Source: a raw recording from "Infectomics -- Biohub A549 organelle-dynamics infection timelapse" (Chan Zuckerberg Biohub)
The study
Live A549 human lung adenocarcinoma cells carrying fluorescent reporters are imaged over time on Mantis, a combined label-free and light-sheet microscope, with or without virus. With this marker the archive holds 16 fields of Zika virus at MOI 5 (well B4) and 4 uninfected fields (well A4). Fields of one well may overlap, so they are not independent replicates.

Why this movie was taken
It is one field of the Zika virus, MOI 5 condition, in a collection on organelle dynamics during infection; it was not chosen for what it shows. Left, fluorescence: green is G3BP1, a cytosolic protein that gathers in stress granules; magenta is pAL17, a viral infection reporter. From general knowledge, not the record, such sensors are anchored in the endoplasmic reticulum and move into the nucleus once cut by the viral protease. Right, label-free phase of the same field, one plane. There are 67 frames, 30 min apart, from 3 to 36 h after infection (taking 'hours post perturbation' as the first frame); 0.227 µm per pixel. Fluorescence is a projection that may not span the cells' depth, shown at gamma 0.7 with fixed contrast; the brightest parts can saturate. Bleaching, drift and focus are uncorrected.

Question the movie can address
Do the distributions of G3BP1 and the reporter, and the cells' appearance, change over time after virus addition, and if so when and in which cells?

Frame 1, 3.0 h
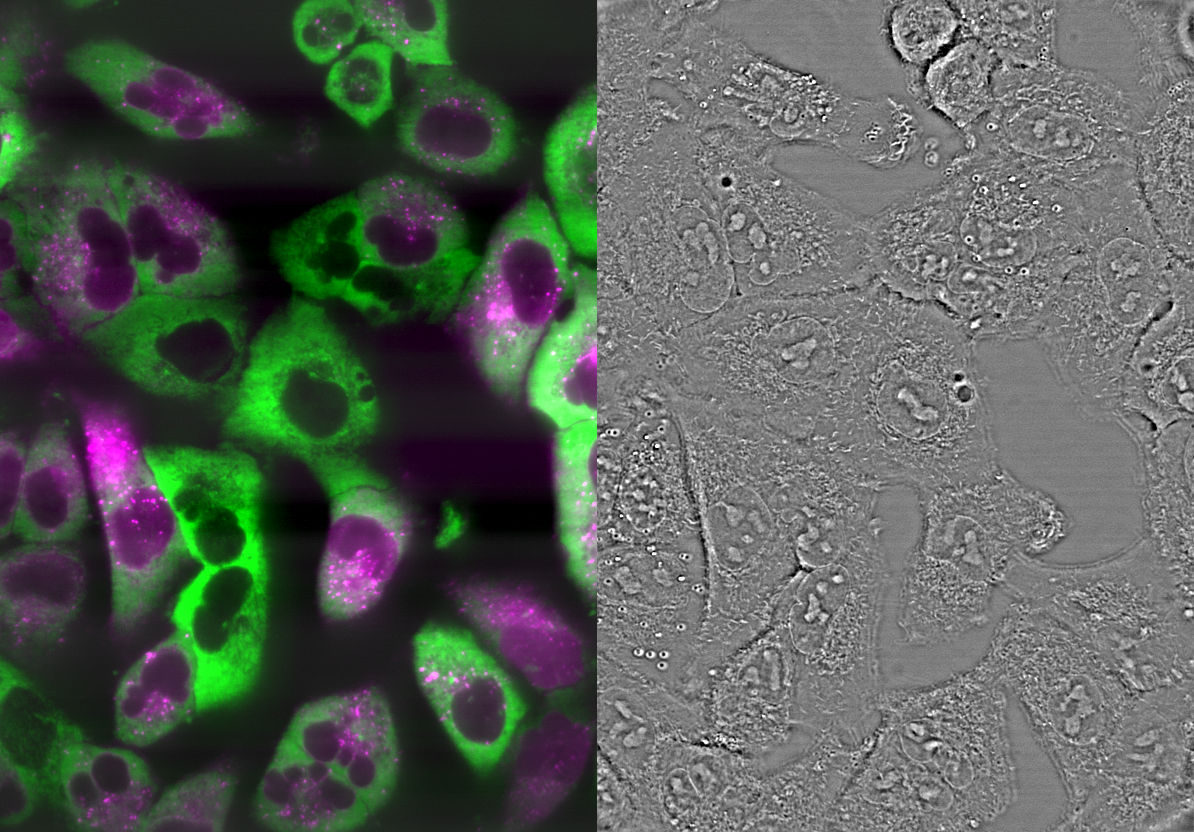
These A549 lung epithelial cells have just met Zika virus and still look like working, unstressed cells. Zika's RNA genome is translated at the endoplasmic reticulum into one polyprotein, which the viral protease NS2B-NS3 helps cut before replication compartments form on ER membranes. If pAL17 is the usual kind of sensor, that protease would free it from the ER to enter the nucleus. G3BP1 reports the host's side: when stress kinases such as PKR stall translation, it condenses with untranslated mRNA into stress granules, a response that Zika is known from other work to suppress.

At 3 h, G3BP1 is smooth through the cytoplasm and kept out of the nuclei, with no clear granules, so there is no sign of a stress-granule response. Its level differs widely between cells, probably reflecting unequal expression. The reporter also varies: some cells have almost none, while others carry cytoplasmic puncta, perhaps in vesicles or lysosomes, and a nuclear haze. That haze probably precedes much protease activity and may be leak, or light from above and below the nucleus, so later nuclear gain must be judged cell by cell. In phase, most cells are flat and spread, with intact nuclear outlines and prominent nucleoli; several nuclei are lobed or multiple, and a few cells are rounded.

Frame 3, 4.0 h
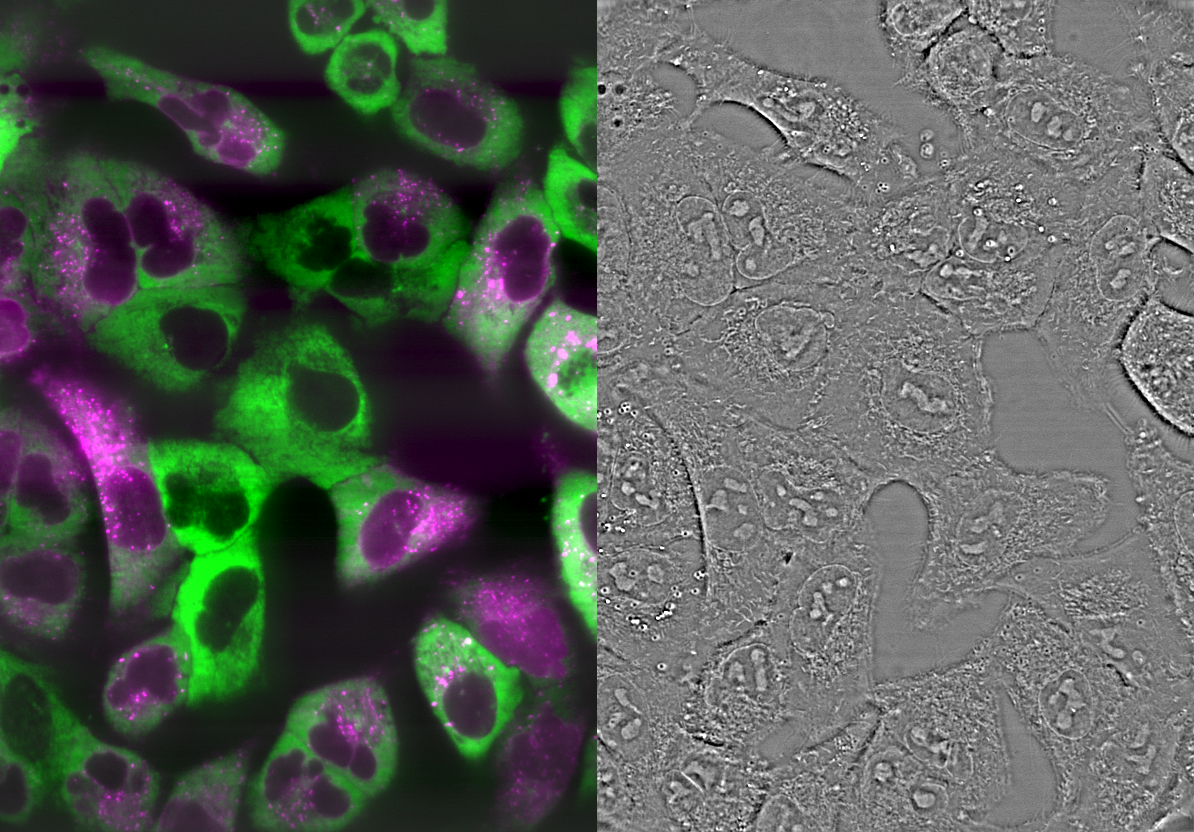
The cells are still carrying out ordinary motility and probably division, with no detectable viral signature in either reporter. G3BP1 stays diffuse and outside the nuclei of spread cells, and no cell shows sustained nuclear gain of pAL17, as expected if viral protein is still scarce this early.

Beside the central gap, one cell broadens into a triangle and extends toward the open space, while its pAL17 puncta shift from below the nucleus to the protruding side. Such puncta probably sit on membrane organelles that reposition as the cell polarises. An elongated upper cell pulls in at 3.5 h, leaving thin retraction fibres, then spreads again by 4 h, so this is reversible motility rather than virus-induced rounding.

At the right margin, a cell rounds up by 4 h; its clear nuclear outline is replaced by an irregular G3BP1-poor centre. This suggests mitotic entry, with the envelope broken down and chromosomes excluding G3BP1, though early injury remains possible until it divides or fails to.

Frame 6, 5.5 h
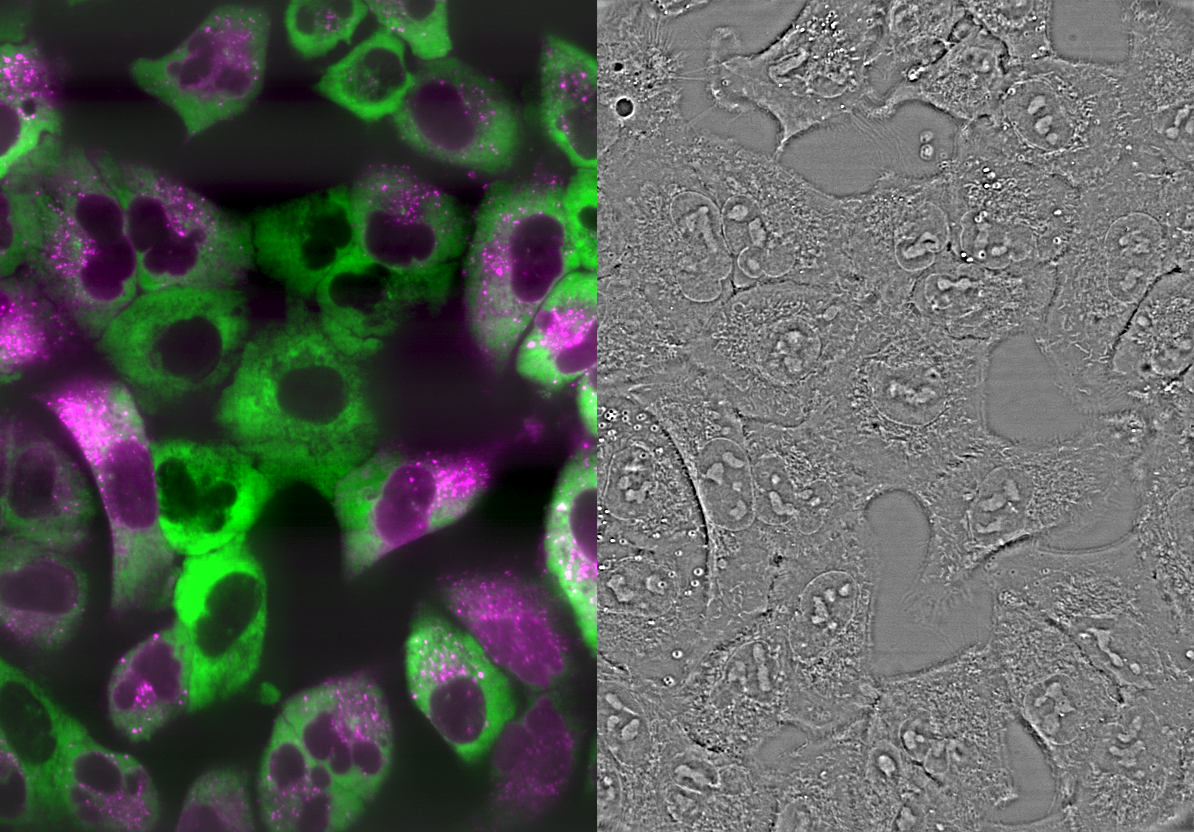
The rounded cell at the right margin has completed division, which supports mitosis over early injury. By 4.5 h it is two small rounded cells, and by 5.0 h the daughter that stays well in view has a nucleus that again excludes G3BP1. It then flattens against its neighbour as adhesions probably re-form. Its pAL17 puncta, scattered through the mother, gather beside the nucleus by 5.5 h, as expected if they are endosomes or lysosomes drawn back by interphase microtubules. Its early nucleus also carries pAL17 signal, partly overlaid by puncta; mitosis opens the envelope, so some reporter could be enclosed without viral cleavage. New daughters are therefore poor evidence of protease activity.

The elongated upper cell draws in its long process by 5.0 h, leaving taut retraction fibres, then spreads a fresh thin lamella by 5.5 h, a second retract-and-spread cycle. In other cells G3BP1 remains diffuse and nuclear pAL17 shows no sustained rise, so neither stress granules nor protease activity is detectable yet.

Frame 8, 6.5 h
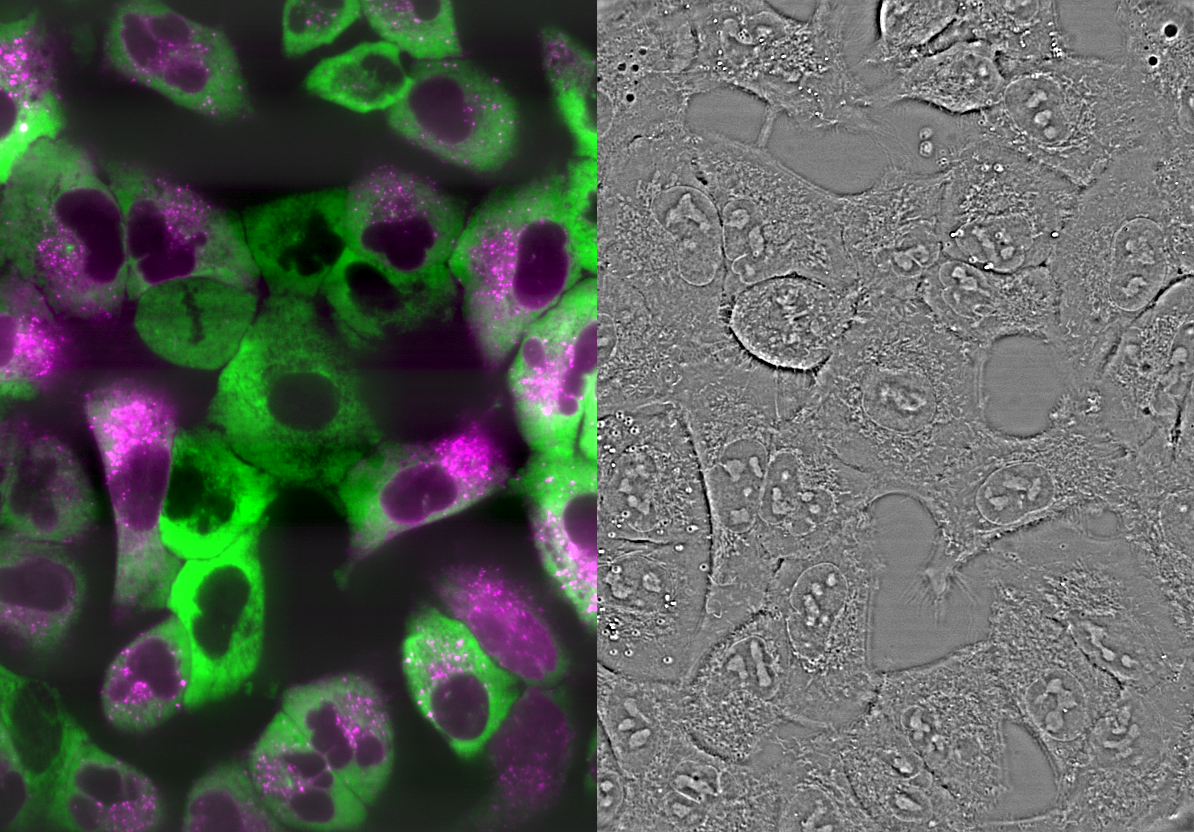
A second cell has entered mitosis, so cell-cycle progression continues 6.5 h after virus addition. Its nucleus still excludes G3BP1 at 5.5 h. By 6.0 h G3BP1 has seeped into a mottled nuclear region and the nucleoli are gone in phase, as expected once the envelope breaks down and cytosolic protein mixes around condensed chromosomes. By 6.5 h the cell has rounded, with short fibres at its edge, and G3BP1 is excluded from a narrow central bar, most likely a metaphase plate seen edge-on. The spindle has therefore probably aligned the chromosomes within an hour. G3BP1 stays smooth here, without granules. This cell has little pAL17, so it says nothing about viral protease.

Beside the central gap, the migrating cell draws its pAL17 puncta into a tighter cluster on one side of the nucleus while its opposite end thins into a tail. Its nuclear pAL17 falls rather than rises from 5.5 h, which argues against accumulating cleaved reporter. Elsewhere neither reporter shows a sustained shift.

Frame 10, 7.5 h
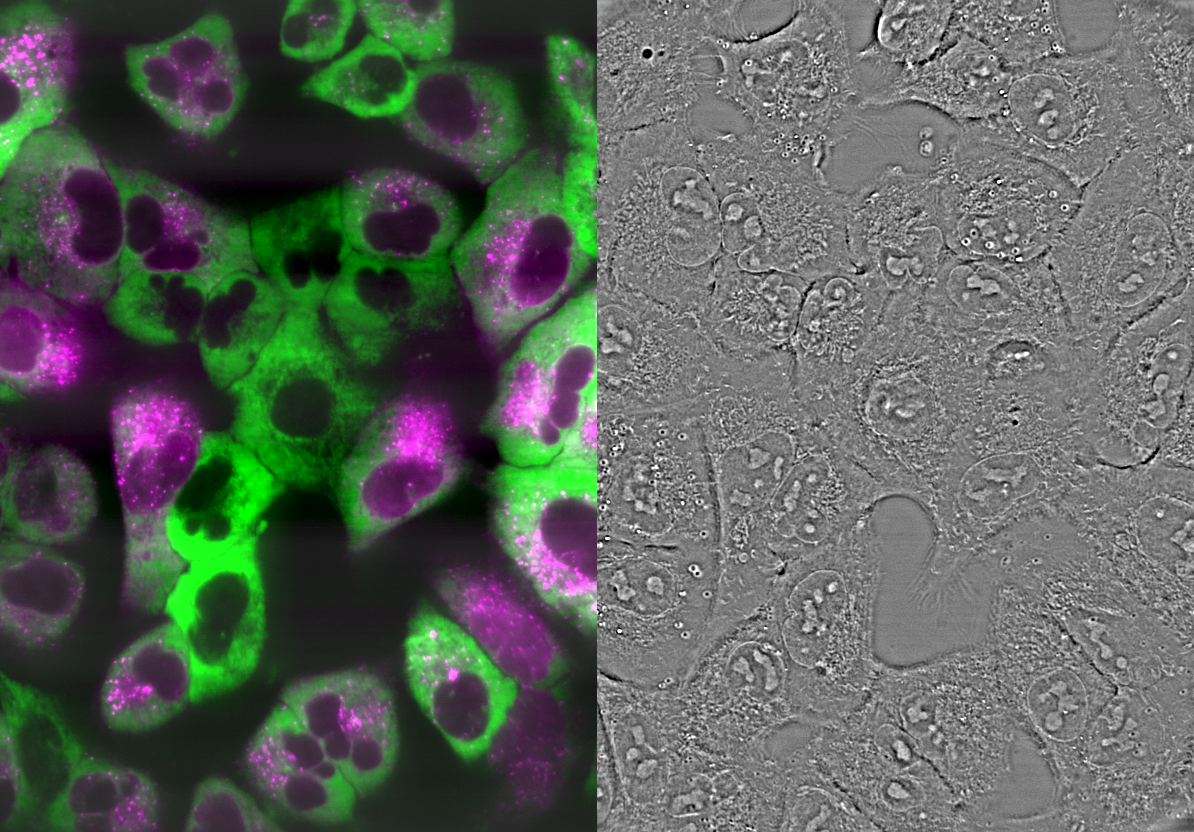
The second mitotic cell completes division, so chromosome segregation and cytokinesis still work at this stage. Its metaphase plate is gone by 7.0 h, and two daughters lie on either side of where it stood, parted by a deep cleft in phase; both nuclei already exclude G3BP1, so their envelopes have probably resealed and regained selective transport. By 7.5 h the daughters have spread against each other and their nuclei are lobed, suggesting that some lobed nuclei here arise as chromosomes are repackaged, without needing infection.

Near the centre, spreading cytoplasm closes the rounded gap between 7.0 and 7.5 h; it carries little G3BP1, so the covering cell is thin there or expresses little. The neighbouring migrating cell retracts both ends and becomes compact, its pAL17 puncta fanning out beside the nucleus. Its nuclear pAL17 brightens slightly, so the earlier fall was probably fluctuation and weak evidence against cleavage. G3BP1 remains without clear granules, and no sustained nuclear pAL17 gain is evident.

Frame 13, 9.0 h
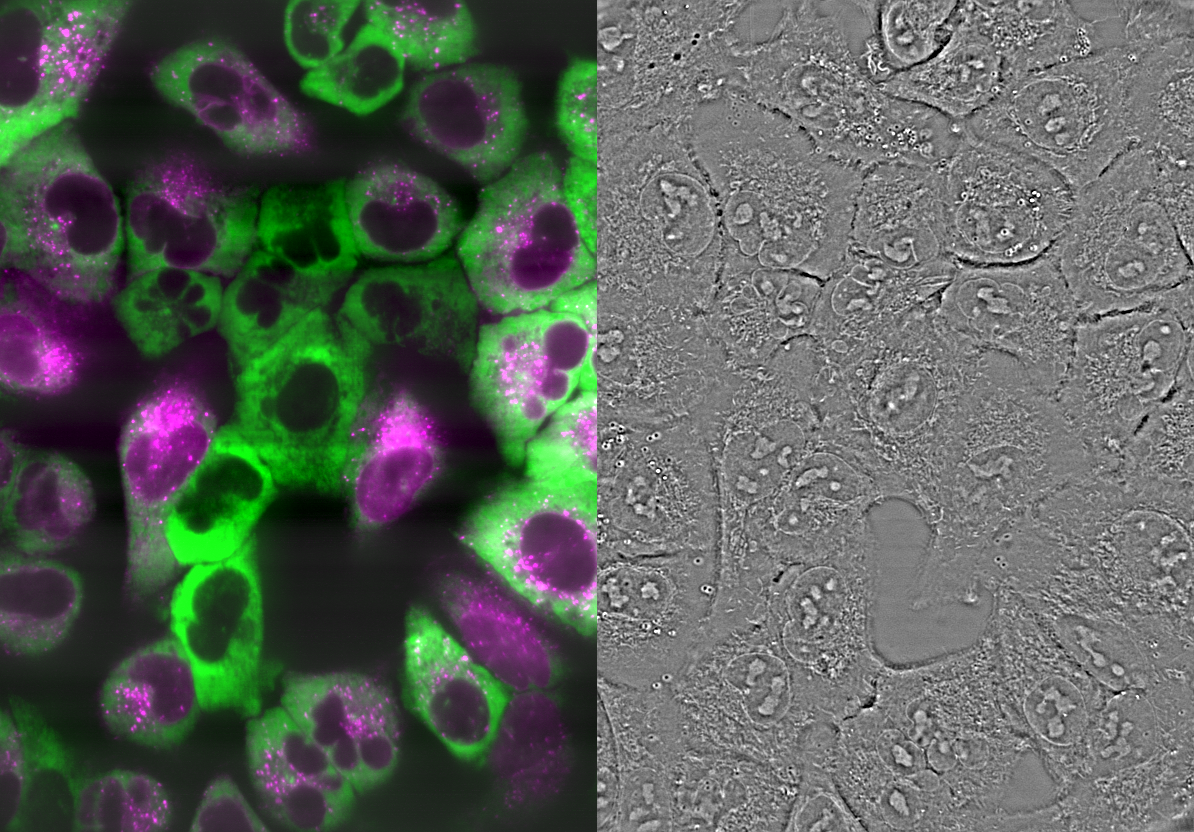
Two strongly reporting cells now show the first candidate pAL17 response. In the migrating cell beside the central gap, nuclear signal climbs over 8.0 to 9.0 h while its puncta pack into a dense cap against one side of the nucleus; the elongated cell to its left shows a similar cap and a brighter nucleus by 9.0 h. Cleaved reporter entering the nucleus could explain this, but the migrating cell has also narrowed and its nuclear outline has blurred in phase, so a thicker cell projecting more signal is equally plausible. A continued rise would favour protease activity.

The two low-pAL17 cells that are probably the recent daughters keep deeply lobed nuclei, one now petal-like with G3BP1-filled cytoplasm between lobes, so their shape has not smoothed after mitosis. The elongated upper cell migrates into and covers the upper gap, carrying puncta toward its advancing end. G3BP1 remains without clear granules, so no stress-granule response is visible.

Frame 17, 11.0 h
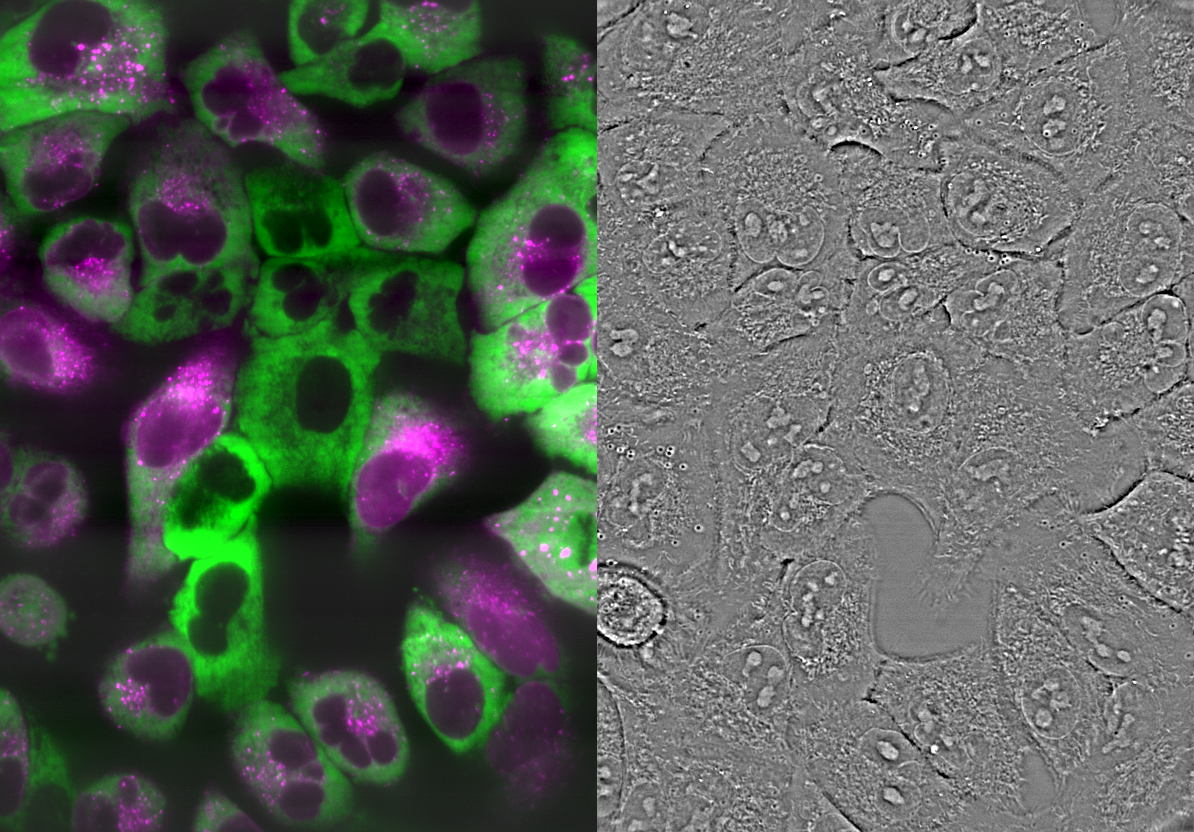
Cell division continues in several cells at once, so virus exposure has not blocked cycling across this field. In the left part of the sheet, a cell still has a closed nucleus at 9.5 h; by 10.0 h G3BP1 has flooded its nuclear region, and by 10.5 h two daughters have formed. Both spread by 11.0 h with G3BP1-poor nuclei, as expected after envelope reassembly.

Two more cells probably enter mitosis by 10.5 h. At the right margin, G3BP1 mixes through a formerly clear nucleus while pAL17 puncta scatter across the cell, consistent with their losing the interphase microtubule array that kept many near the nucleus. At the left margin, another cell rounds up and by 11.0 h has small protrusions, so early death remains possible until it divides.

The migrating cell's nuclear pAL17 levels off while its cap fans sideways, weakening the case for protease activity. Its elongated neighbour shows no clear further gain either. G3BP1 still forms no clear stress granules.

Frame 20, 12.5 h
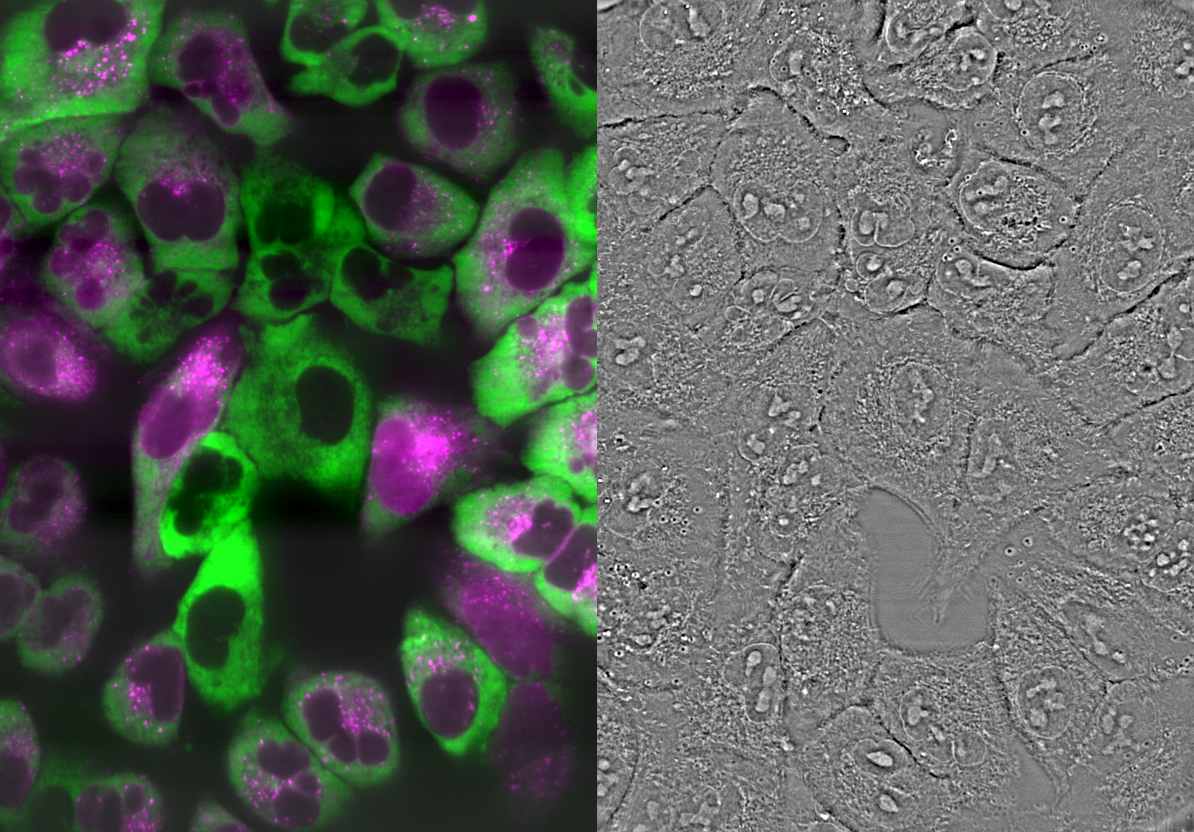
Both cells left in doubt at 11.0 h complete division, so the rounded cell at the left margin was in mitosis rather than dying. Each is two daughters by 11.5 h, and these flatten over the next hour. At the right margin, the daughter in fuller view rebuilds its nucleus in steps: an irregular G3BP1-poor patch at 11.5 h, a rounded nucleus at 12.0 h, then distinct lobes by 12.5 h. Phase now shows many small nucleoli there, as expected when they reassemble after mitosis. Its pAL17 puncta gather into a star beside the nucleus by 12.0 h, probably around the centrosome as interphase microtubules recover.

The earlier pair of daughters at the left also now has multilobed nuclei, reinforcing lobing as a frequent sequel to division here.

The migrating cell's nucleus rounds and its pAL17 rises by about a third in areas clear of puncta, well above the puncta-free cytoplasm, while the G3BP1 haze over the nucleus does not rise. Neither overlapping puncta nor a thicker cell explains that easily, so entry of freed reporter is now a serious candidate in this one cell. No clear stress granules form.

